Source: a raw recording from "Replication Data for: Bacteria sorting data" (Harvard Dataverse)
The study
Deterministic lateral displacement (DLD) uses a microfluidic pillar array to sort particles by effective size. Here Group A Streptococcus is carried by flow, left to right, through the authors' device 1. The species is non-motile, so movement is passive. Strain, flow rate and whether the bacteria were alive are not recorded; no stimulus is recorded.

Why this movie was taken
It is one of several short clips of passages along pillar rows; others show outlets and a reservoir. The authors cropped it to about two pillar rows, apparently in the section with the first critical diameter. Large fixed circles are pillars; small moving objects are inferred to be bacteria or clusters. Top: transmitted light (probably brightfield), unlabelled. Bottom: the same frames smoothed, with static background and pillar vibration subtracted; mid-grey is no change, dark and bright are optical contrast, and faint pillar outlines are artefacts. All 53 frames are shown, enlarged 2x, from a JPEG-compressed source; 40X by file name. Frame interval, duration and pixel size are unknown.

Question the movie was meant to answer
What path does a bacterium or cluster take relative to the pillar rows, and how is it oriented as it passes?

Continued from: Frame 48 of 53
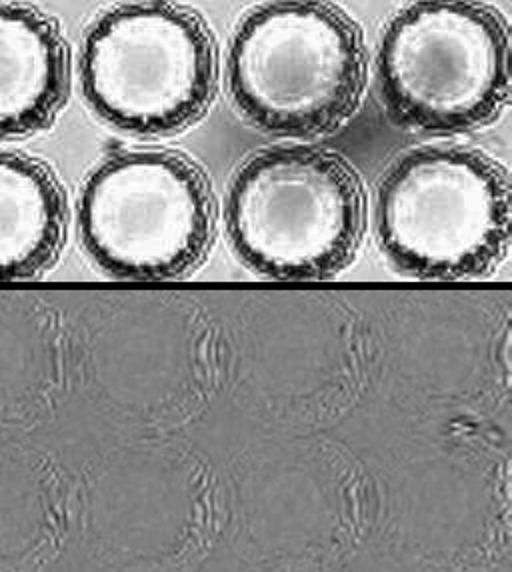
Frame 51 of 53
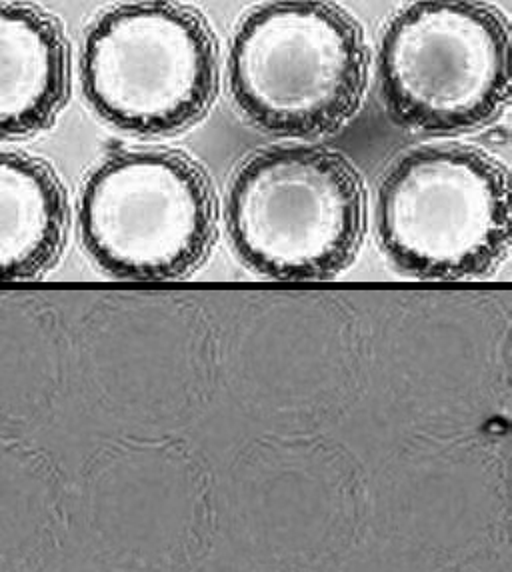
The spreading stream beyond the fourth gap tilts the leading lobe of the streptococcal cluster a little farther toward the lower row, from just under 15 to perhaps 17 degrees, and their separation shortens slightly. Both changes rest on one step before the lobe leaves view, so they are tentative, and the rest of this turn cannot be followed.

The bulky body advances in nearly equal steps, shorter than in the gap, at constant height. It has switched from a mainly bright body to a mainly dark one with a compact bright centre, much as it looked in the first pore. A different object in another clip of this field switches back at the same place, so leaving the shaded lane explains this better than rolling; clearing the pillar edges explains the end of the banding.

The cluster has now passed four gaps in one lane without a visible bump. Its centre lies on the upper-row side of mid-lane, whereas in the first pore it lay toward the lower row, so it has shifted by more than the rows' own slope. That does not settle its sorting mode: in DLD generally, large particles stay along a row, but small ones also do so between lane changes, and four pillars may be too few to tell.

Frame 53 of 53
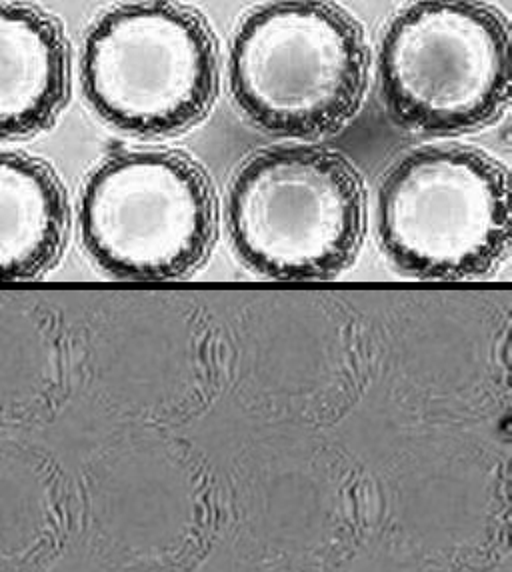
The slowing stream of the fourth pore carries the streptococcal cluster out of view, still in the lane it entered. The rear edge of its body advances by shorter steps, as expected where streamlines spread, though the body is already cut off, so the slowing is approximate. Its height stays constant, with no late bump or lane change. Its dark rim and bright centre persist while they can be seen. The lobe is gone, so how far it turned toward the lower row stays unknown.

No other bacterium clearly follows. One very faint dark mark, just beyond the second gap in the last frame, seems to have moved at flow-like speed and may be a cell far from focus; the stronger ripples at pillar edges are vibration. The speck on the lower pillar has stayed put throughout, so it is stuck material of unknown identity.

Across the clip, the cluster stayed in one lane but crossed from its lower-row side to its upper-row side. It was close to alignment in the gaps after the first and variably tilted between them, with its parts repeatedly drawing together and apart. The lobe led by about two to three and a half frames throughout, so speeding and slowing of the flow explains the spacing whether the two were linked or merely neighbours. Linkage, cell number, viability and sorting mode remain unproven.

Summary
Group A Streptococcus cannot swim, so the fluid sets the path of its cells. Between pillars, streamlines converge and accelerate into each gap, then spread and slow in the pore beyond, drawing neighbouring parts of an object apart and aligning them before bringing them together and turning them crosswise. Times are frame numbers because the frame interval is unknown.

By frame 4 the flow carried in one object, probably a small clump or folded chain with a leading lobe. It turned to about 50 degrees in the first pore (frames 9–11), swung back (frame 13) and lay about 10–15 degrees off the flow in the second gap (frame 18). Body and lobe then drew together beyond the gaps (frames 20–23, 34–37, 48–49) and apart on the approaches (frames 27–31 and, less securely, 42). The clump passed four gaps without visible sticking and was leaving view at frame 53. It looked mainly bright in the third pore (frames 31–44) and dark elsewhere; a different object in another clip of this field does the same at the same places, so this is uneven illumination, not a change in the cells. The speck on the lower pillar never moved, so it is stuck material of unknown identity.

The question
The movie answers this partly. The path is clear for one object: the cluster stays in the lane between the two rows, with no visible bump or lane change (frames 4–53). Within the lane it does not simply follow the rows. They slope about 0.7 degrees toward the upper row, but the body climbs about 2 degrees, moving from the lower-row side of mid-lane (frame 11) through the middle (frames 23–39) to the upper-row side (frames 50–51). The shift beyond the rows' slope is about 7% of the row spacing. Some may reflect refolding, since the body's lower edge recedes most, but a slight push from lower pillars is possible. The authors labelled the clip "displaced". In two other clips so labelled, from another field, clusters ride close to the lower row, climbing over each pillar and dipping into each pore; that pattern is not seen here. Four pillars cannot identify the sorting mode: a comparable array needs 60 per period, and in displacement mode particles follow the array direction [PMC13118485].

Orientation is approximate. The lobe leads, nearly aligned in the later gaps (frames 32–34, 46–47), and mid-pore tilt falls from about 50 degrees (frame 11) to 10–15 (frame 25), then under 5 (frame 42).

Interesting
1. Body and lobe repeatedly draw together and apart, yet the lobe leads by about 2–3.5 frames throughout. Two unattached objects on nearly the same streamline would behave like this, so the cycle is no evidence of a flexible septal link. Still, the lead does not drift steadily, whereas in another clip of this field a trailing object catches up a separate one within a pore, so linkage remains plausible. Confidence in the cycle is moderate, and in linkage low. Membrane or cell-wall staining with fast, high-magnification imaging, before and after mild chain disruption, would test it.

2. Similar pores produced different tilts, and the lobe probably switched from the upper-row to the lower-row side (tentatively frame 37, more clearly frames 48–49). Entry angle and folding may therefore change the width a clump presents to the pillars. Confidence is moderate for the varying tilt and low for its cause. Many clumps could be tracked in three dimensions and compared with rigid particles and flow simulations.

3. The cluster passed the stationary speck and pillar edges without visible slowing (frames 13–18), so any adhesion was too weak or brief to detect. Confidence is low with one passage and unknown depth. Repeated passages over bare and fibronectin-coated pillars, using live, killed and adhesin-deficient cells, would test this.

